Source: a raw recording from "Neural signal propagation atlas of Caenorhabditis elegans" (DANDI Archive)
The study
The authors stimulate single head neurons of immobilized, awake C. elegans one at a time with a cell-sized two-photon spot, usually about every 30 s, while imaging calcium across the head. They ask how activity propagates between neurons and how this compares with the anatomical wiring.

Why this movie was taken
It is one excerpt of many such recordings, not chosen for what it shows, and may be uneventful. The animal is a young adult, wild-type background (AML462), expressing nuclear GCaMP6s (brighter = more calcium) and the light-activated actuator GUR-3/PRDX-2 throughout its neurons. Left: fluorescence; small spots are neuronal nuclei. Right: change from the first 7 s (orange up, blue down, saturating at ±100%, each frame averaged with the one before). A ring marks the laser's aim from 3 s before a pulse and is red during it. Pulses: I1L at 7.5-8.0 s (17% from left, 39% from top of each panel); an unidentified neuron at 38.3-38.8 s (48%, 44%). Each frame is a maximum projection of about 25 planes, so depth is lost; 2 volumes/s, 0-59 s. No motion or bleaching correction: movement gives paired orange and blue edges, and a flash only during a pulse can be laser artefact. Scale not recorded; the view may be rotated or mirrored.

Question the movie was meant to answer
Does calcium change in the targeted neuron or in other neurons after each pulse, and if so where, when and in which direction?

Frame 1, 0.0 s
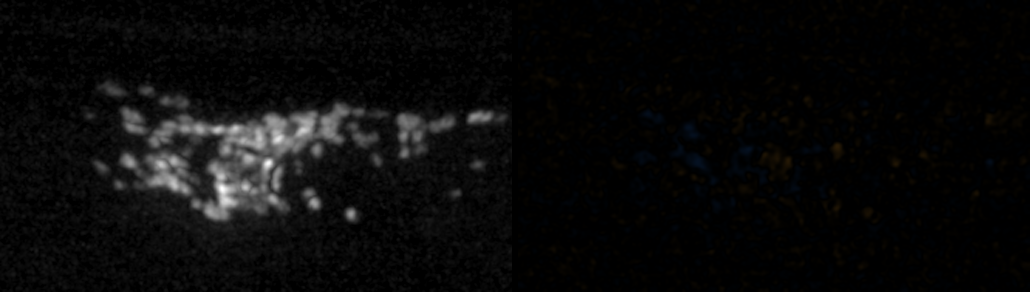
The worm's brain is at rest, with its neurons holding individual baseline calcium levels before any stimulus. Each spot is a neuronal nucleus, where GCaMP6s reports calcium that follows cytosolic calcium with some delay. The nuclei crowd into the head ganglia around the nerve ring, the neuropil where most head neurons synapse. A thinner row extends away from them, probably the front of the ventral cord, which would put the nose toward the sparse end where I1L is targeted.

C. elegans neurons mostly signal with graded potentials, through chemical synapses, gap junctions and neuropeptides. The two-photon spot will activate GUR-3/PRDX-2 in one cell, and calcium elsewhere will show whether its activity spreads. I1L is an informative choice: it belongs to the pharyngeal nervous system, which anatomical wiring links to the rest of the brain mainly through gap junctions between I1 and RIP. Its signals therefore have a narrow known route out, although released peptides could bypass it.

At present the difference from baseline is weak: a patch of anterior ganglion nuclei sits slightly below its early average, while scattered nuclei behind sit slightly above. This could be spontaneous activity, common in awake immobilized worms, or slight movement. Brightness differences between nuclei may reflect sensor expression and overlap in depth as well as calcium.

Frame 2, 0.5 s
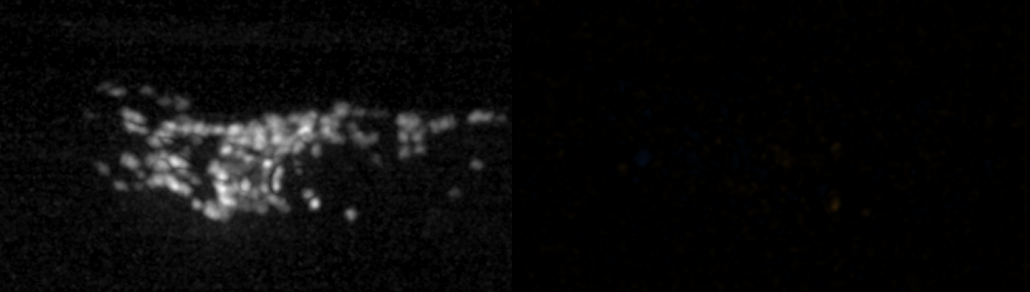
The resting network shows no coordinated change in calcium over this half second, which still precedes any stimulus. The weak dip across the anterior ganglion nuclei is almost gone, leaving one small patch below baseline and a few faint spots above it farther back. I would now read that dip mostly as slight movement or noise rather than a shared fall in neuronal activity: nuclear GCaMP6s is too slow to make a whole group of neurons recover this quickly, and averaging with the previous frame also quiets the difference here.

Within the ganglia, a few nuclei look brighter while immediate neighbours look dimmer, without moving much. Small shifts of nuclei relative to the imaging planes probably explain this mix, although a small spontaneous change in a single neuron cannot be excluded. Flicker of this size in single nuclei sets the level that any later response to I1L must exceed and outlast.

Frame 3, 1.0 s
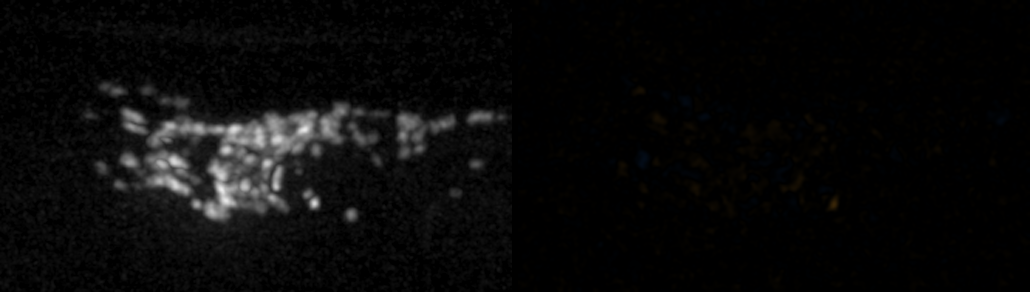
The brain remains in its resting state, with no calcium change that spreads through a ganglion or along the row of nuclei behind it. The weak increases and decreases are now more numerous, but they are mixed among neighbouring nuclei. Shared synaptic drive would more likely shift a connected set of neurons in a sustained way.

Within the central ganglia, one compact nucleus dims slightly and another becomes rounder, while their neighbours hold position. Tissue moving slightly in depth, perhaps from residual muscle or pharyngeal activity, is the likeliest cause.

Two weak differences persist: one anterior ganglion nucleus remains below its early average, and an isolated pair of nuclei behind the ganglia still has a raised edge. The first could be low calcium in a single neuron, but frame averaging favours persistence; the second, confined to an edge, looks like displacement. The faint nucleus near I1L's target shows no clear change, so its baseline appears quiet.

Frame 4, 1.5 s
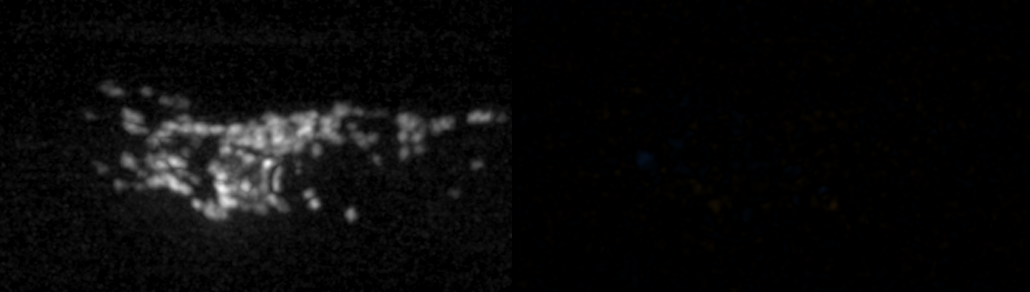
The resting network stays quiet, and the scattered increases and decreases of the last half second have mostly faded without spreading. Such brief, mixed changes fit slight tissue movement better than synaptic activity. Within the central ganglion, an elongated nucleus dims and bends slightly as the compact nucleus beside it brightens, as expected if both shifted relative to the imaging planes, though a small calcium rise in the compact one cannot be excluded.

The one difference that stands out is the anterior ganglion nucleus that still sits below its early average while its surroundings settle. Frame averaging spans only two volumes, so it no longer explains this persistence well, and a truly low calcium level in that neuron becomes more plausible. Because the reference covers the first 7 s, the neuron may simply be dimmer now than it will be later in that window; slow drift in depth could look the same. With no pulse yet, any such change would be spontaneous.

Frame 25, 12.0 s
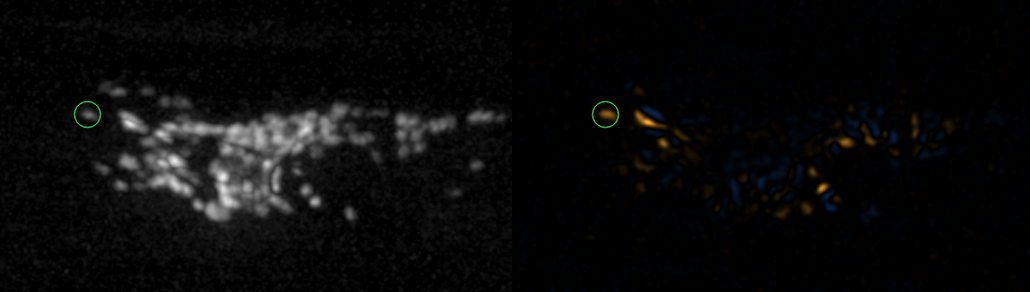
I1L has responded: its nuclear calcium leaves baseline about 10.0-10.5 s, two seconds after the pulse ended, and has almost tripled by 12.0 s and is still climbing. With the laser off, this cannot be a light artefact, and the gain fills the nucleus with no loss beside it. GUR-3/PRDX-2 probably depolarized the cell; slow actuator signaling and delayed calcium entry into the nucleus could both contribute to the late rise.

From 10.0 s the tissue also jerks repeatedly, with paired gains and losses strongest around the rounded gap, probably the pharynx's terminal bulb. Optogenetic activation of I1 raises pumping rate (PMC5760098), so pharyngeal contraction driven by I1L is a good candidate. One similar twitch at 6.0 s, before the pulse, means spontaneous contraction cannot be excluded.

Two anterior neurons may have been active too. The nucleus that was low at first brightened by about half at 5.5-6.0 s, before any stimulus. One of the pair nearest I1L brightened from 8.0-8.5 s and gained about 75% by 9.5 s, before the jerks and before I1L's own nuclear rise, so it may report light spread, fast coupling, coincidence or a shift in depth.

Several central nuclei fell together by about 15% near 7.5-8.5 s, too synchronously for separate calcium declines and probably a shift in depth; one continues downward to nearly 30%.

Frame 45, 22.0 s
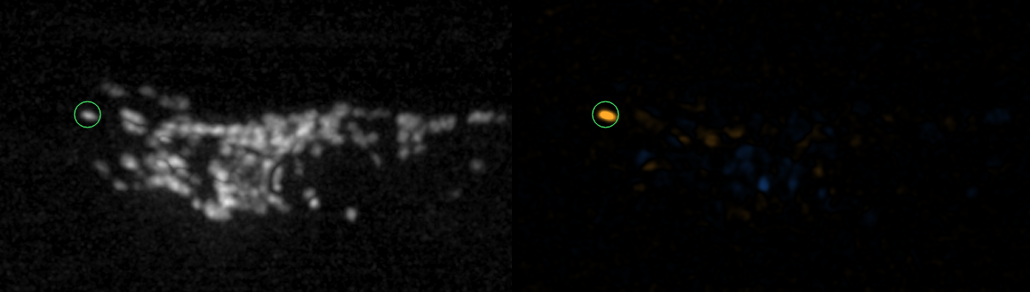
I1L calcium has peaked: it reached roughly five times baseline by about 14.5 s, held that level to about 19.5 s and is slightly lower at 20.5-22.0 s, 14 s after its pulse ended. GUR-3/PRDX-2 signaling probably outlasts the light, keeping I1L depolarized; slow nuclear calcium clearance could also prolong the signal.

The tissue jerked on and off until about 19 s and has since settled, so movement spanned I1L's rise and plateau. That fits pharyngeal pumping driven by I1L, though it stopped while I1L calcium was still high, as it would if contraction followed electrical activity rather than residual calcium.

The rest of the head shows no comparable lasting increase. The nearest anterior nucleus returned to near baseline by about 20 s; movement shaped much of its later signal, but a brief calcium rise there remains possible.

Several central ganglion nuclei have dimmed further. One is now about half its starting brightness and kept falling after the tissue settled, while most nuclei kept theirs, so neither bleaching nor movement within the plane explains it. A real fall in calcium, by inhibition or spontaneous quieting, is the better reading, although slow drift in depth is not excluded. Strong I1L activation therefore need not drive obvious widespread excitation.

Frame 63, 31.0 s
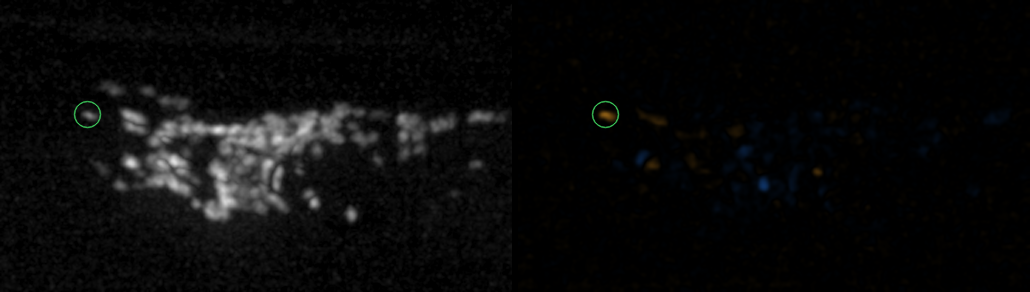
I1L is recovering: its nuclear calcium has fallen below half of its peak gain by about 27-29 s and is still about twice baseline at 31.0 s, 23 s after the pulse ended. Between 29.5 and 31.0 s the signal only fluctuates, so most of the fall came earlier. GUR-3/PRDX-2 signaling is probably winding down while pumps clear calcium from the cytosol, and the nucleus follows. Bleaching is an unlikely cause, since most other nuclei keep their brightness.

No other neuron shows a comparable rise and fall. The nearest anterior nucleus gains mainly along an elongated edge, and another anterior nucleus has a gain beside a loss, both best explained by displacement. A small isolated gain behind the central ganglia is too weak to assign to I1L.

The dimmest central ganglion nucleus keeps falling while I1L declines, to nearly 60% below its start, and a second has slipped from about 27% to nearly 40% below. This weakens the case for inhibition that closely tracks I1L calcium, although a lasting effect, spontaneous low activity or drift in depth remains possible.

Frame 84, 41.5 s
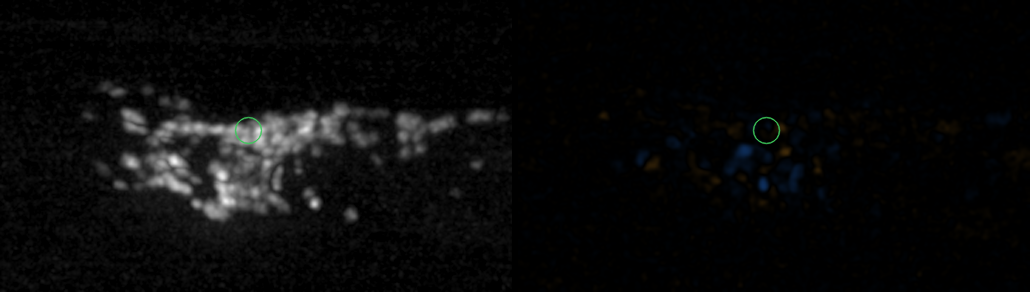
I1L has almost returned to its resting calcium: its nucleus is faint again, with only a trace of gain left at 41.5 s. Its response therefore rose over seconds, stayed high for more than ten and then reversed, as expected if GUR-3/PRDX-2 signaling ended and calcium was cleared.

The second pulse produced a flash at its aim point at 38.5 s that was gone by 39.0 s, a laser artefact. The nucleus at the aim point shows no calcium rise 2.7 s after the pulse. The first sign of a response is instead in a nucleus just behind it on the ganglion side, which has gained nearly 20% at 41.5 s, well above its earlier flicker. A faint gain also borders the posterior side of the aim point. These could be neurons lit directly, early followers or the true target, since depth is lost.

The dim central nuclei are not a new response to this pulse. One had already lost about 60% of its brightness and another about 40% before it, and the second has only continued its slow decline to nearly half. Such a gradual fall over tens of seconds fits a lasting quiet state or drift in depth better than fast inhibition by the second target.

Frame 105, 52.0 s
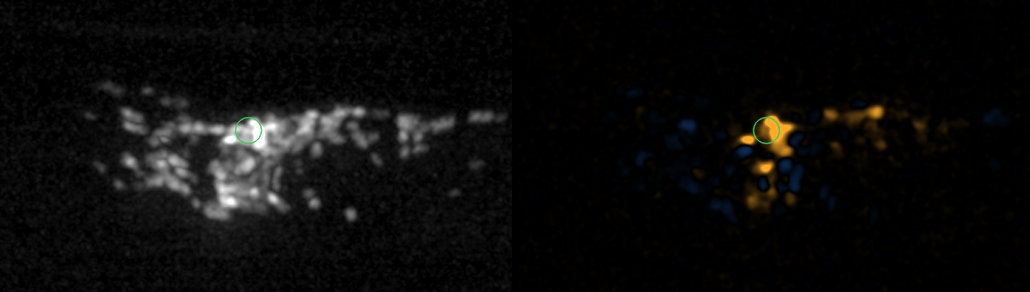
A group of central neurons has become strongly active after the second pulse, in a clear order. The nucleus just behind the aim point on the ganglion side rose first and reached the display's limit by 43.0 s; a second nucleus deeper in the ganglion started at about 42 s and was strong by 45-46 s. Cells along the posterior side of the aim point followed from 43-44 s, and the cell just in front of it and the nucleus at its centre only from about 45 s; the centre is still partly raised at 52.0 s. The row farther back joined at about 44-46 s, with its strongest nucleus still rising. By 52.0 s the first responder is already falling.

These gains fill nuclei and far exceed neighbouring losses, ruling out flicker and simple displacement. GUR-3/PRDX-2 probably depolarized the target, but light spreading in depth could have activated adjacent cells directly. The staggered row is better explained by synapses, gap junctions, peptides or a coincident spontaneous event; nuclear calcium lags electrical activity too much for this order to prove a route. I1L's strong response produced no comparable recruitment.

Several nuclei dim at 41.5 s remain dim. A nucleus beside the first responder has newly dropped to over 40% below baseline as its neighbours rose, and two anterior nuclei and the farthest posterior ones also dim. Inhibition is possible for these, though shifts in depth could contribute.

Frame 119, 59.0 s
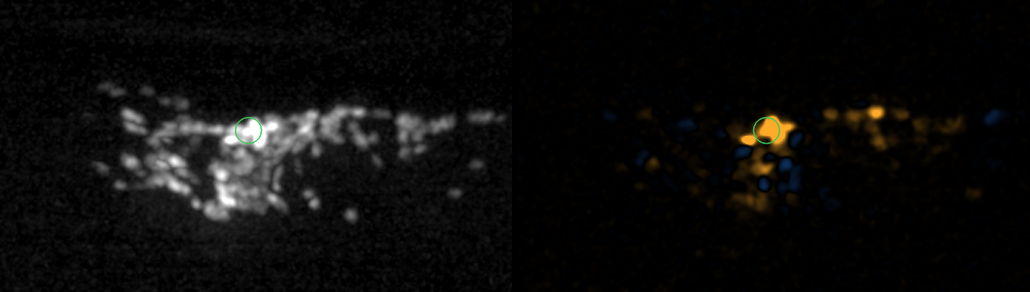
Activity at the second target is shifting between cells 20 s after the pulse. The nucleus at the aim point, only partly raised at 52.0 s, has filled in and is at or near the display's limit from 57.5 to 59.0 s, and its immediate neighbours stay high. The nucleus behind it on the ganglion side, by contrast, has now lost more than half its gain, and the next nucleus in the ganglion is declining too. Neighbouring nuclei hold position, so calcium changes fit better than displacement. Slow GUR-3/PRDX-2 signaling probably sustains the target, but if that is the nucleus at the aim point, adjacent cells reached high calcium first and are recovering first, perhaps through direct light spread or coincident activity.

The posterior row stays elevated, strongest in one nucleus that has plateaued, while a cell farther back has nearly returned to baseline. Synaptic, electrical or peptide recruitment by the target is plausible but unproven.

The anterior dimming has largely faded, which argues against lasting inhibition there and against bleaching. A few nuclei beside the active cells remain low, one still falling to about half its starting brightness, where inhibition or a persistent shift in depth could both contribute. Without repeated trials, spontaneous activity remains an alternative for the distant changes.

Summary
This head nervous system was largely quiet at first, apart from one anterior nucleus that brightened briefly at 5-7 s, then responded very differently to two stimuli. Light-activated GUR-3/PRDX-2 probably depolarizes the targeted neuron and admits calcium, which nuclear GCaMP6s reports with delay; synapses, gap junctions and peptides can then pass activity on. After the 7.5-8.0 s pulse, I1L calcium rose from about 10.0-10.5 s, peaked at roughly five times baseline from 14.5 to 19.5 s, was lower by 31.0 s and nearly at rest by 41.5 s. Tissue jerked repeatedly from 10 to 19 s. No other neuron clearly followed I1L's course. After the 38.3-38.8 s pulse, a nucleus just behind the aim point rose first, from about 41.5 s, and saturated the display by 43.0 s. Another central nucleus rose from about 42 s, cells along the posterior edge of the aim point from 43-44 s, and the posterior row from about 44-46 s. The nucleus at the aim point rose only from about 45 s, approaching saturation by 57.5 s, as the first responder recovered. A few central nuclei stayed dim.

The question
Largely answered for where, when and direction, not for cause. I1L calcium clearly rose after its pulse and reversed. The nearest anterior nucleus brightened by about 75% at 8.5-12 s and reversed by about 20 s, but it did so before I1L's nuclear rise and movement then overlapped it, so spread is unproven. After the second pulse, calcium rose beside the aim point about 3 s later, well after the laser was off, then in more central cells and the posterior row over the next 1-5 s, sustained in most to 59.0 s. Decreases occurred too: two central nuclei fell slowly from about 8 s, long before the second pulse, whereas one beside the first responder, with anterior and far posterior nuclei, dimmed mainly after it. With one pulse per target, the movie cannot separate direct light spread, network propagation and spontaneous activity.

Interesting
First, strong I1L calcium recruited no clear lasting followers, yet repeated tissue jerks coincided with its rise and plateau. I1 meets the rest of the nervous system through one wired link, gap junctions with RIP, and activating it raises pumping (PMC5760098), so its main output here may have been pharyngeal muscle. Predicted peptide links from I1 to the rest of the brain are extensive (PMC7615469) but left no clear trace within this minute. Confidence is moderate for the coincidence, low for cause, since one twitch preceded the pulse; repeated pulses with pharyngeal imaging, and with RIP ablated, would test it.

Second, cells beside the second aim point reached high calcium before the nucleus at its centre, and the earliest also recovered first. They may have been lit directly, be coupled to it, or include the true target. Confidence in the order is high, in the cause low, because depth is lost. Unprojected volumes, neuron identification and offset pulses would help; gap-junction and unc-13 mutants would separate electrical from synaptic recruitment.

Third, one central nucleus faded steadily from about 8 s to nearly 60% below its start by 31 s and remained low amid active neighbours at 59.0 s. It kept falling after the jerks ended, which favours a neuron entering a lasting low state, perhaps inhibited or spontaneously quiet, over simple movement. Confidence is low to moderate; slow drift in depth remains possible, and imaging with a calcium-insensitive marker, plus sham pulses, would decide.

